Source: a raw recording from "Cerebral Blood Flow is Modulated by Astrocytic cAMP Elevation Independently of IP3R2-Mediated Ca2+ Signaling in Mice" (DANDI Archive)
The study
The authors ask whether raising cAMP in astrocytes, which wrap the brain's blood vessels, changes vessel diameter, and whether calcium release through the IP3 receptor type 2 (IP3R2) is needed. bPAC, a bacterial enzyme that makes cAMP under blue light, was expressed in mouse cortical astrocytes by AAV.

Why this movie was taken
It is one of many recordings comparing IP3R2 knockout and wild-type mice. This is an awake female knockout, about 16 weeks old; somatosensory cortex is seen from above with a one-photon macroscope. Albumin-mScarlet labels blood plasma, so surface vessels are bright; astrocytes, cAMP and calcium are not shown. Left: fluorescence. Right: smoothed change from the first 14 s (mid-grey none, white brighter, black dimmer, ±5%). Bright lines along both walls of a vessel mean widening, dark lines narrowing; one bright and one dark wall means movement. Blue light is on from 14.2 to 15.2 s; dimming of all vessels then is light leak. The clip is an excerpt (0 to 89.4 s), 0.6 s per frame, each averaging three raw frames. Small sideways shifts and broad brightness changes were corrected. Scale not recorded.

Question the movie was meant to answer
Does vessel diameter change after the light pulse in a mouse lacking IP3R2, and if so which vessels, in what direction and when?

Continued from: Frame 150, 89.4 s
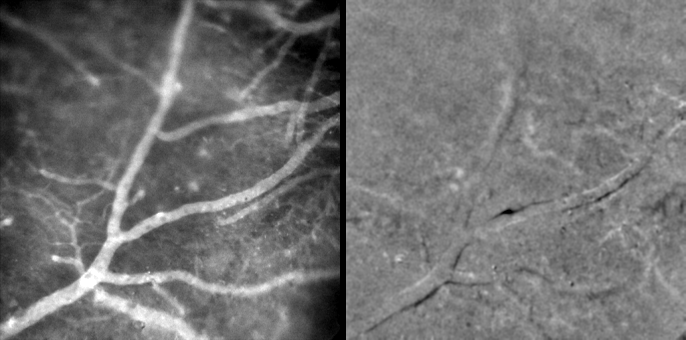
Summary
Smooth muscle sets arterial calibre, while pressure and brain movement also shift vessel walls in an awake mouse. The trunk and its middle and lower branches, probably one arterial tree, swung within about 4% of rest every few seconds before the light. The pulse at 14.2 to 15.2 s should have made bPAC produce cAMP in unseen astrocytes. The tree widened about 5% at 15.0 s and 13% at 15.6 to 16.2 s, then halved that by 16.8 s. It stayed about 3% wide to 18.6 s, touched rest and widened 4.5% at 21.0 s.

It then undershot by 2 to 4% for much of 22.2 to 30 s. Later swings were about the pre-light size, except a 7% widening at 60.6 s. The upper branch widened only 2 to 3%, but held this from 15.6 to about 22 s; the wide bottom vessel hardly changed. Selectivity and preserved edge sharpness make defocus or general venous filling unlikely for the main dilation.

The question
The movie answers this partly. After the light, the trunk, middle branch, lower branch and fine side vessels dilated from 15.0 s, peaking 1.4 to 2 s after light onset, so a short dilation of over 10% can occur without IP3R2. It was not sustained: the tree was at rest by about 19.5 s, widened once more at 21 s and was then slightly narrow until 30 s.

Astrocyte cAMP is not shown to be the cause. The timing matches ordinary sensory dilation of pial arteries in awake mice, which peaks 1.3 to 2 s after stimulus onset [PMC7481125], and blue light alone can dilate arterioles [PMC5290324]. The tissue also moved at 15.0 to 15.6 s, so a startle is possible. No other widening here exceeded about half the post-light one, so chance coincidence is unlikely but not excluded. A second recording of this mouse widened similarly after the light, but at least as much later without it. Two other knockouts and one of two wild types also widened around the pulse, each with comparable widenings at other times. No-bPAC and sham-light trials are needed.

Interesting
1. The tree responds together (15.6, 40.8 and 60.6 s), while the upper branch widens slightly, later falls slowly and skips the swings. The tree is probably arterial and the upper branch a vein passively distended by inflow, crossing the trunk rather than joining it. Moderately sure. Red-cell flow direction and smooth-muscle actin labelling would test this.

2. The two largest widenings, after the light and at 60.6 s, both come with tissue movement and are followed by narrowing, whereas the 40.8 s swing has no such movement. Arousal or body movement could drive both, with arterial tone overshooting afterwards. Timing is clear, cause uncertain. Pupil, whisker and locomotion recording with sham light would separate these.

3. Fine vessels change independently of the tree. The kinked vessel brightens at 16.8 s and stays bright for about a minute, fading only near 80 s, whereas a patch left of the trunk began growing before the light. Plasma and red-cell redistribution in capillaries could do this; refocusing remains possible. Low confidence. Two-photon volumes with labelled red cells would tell.

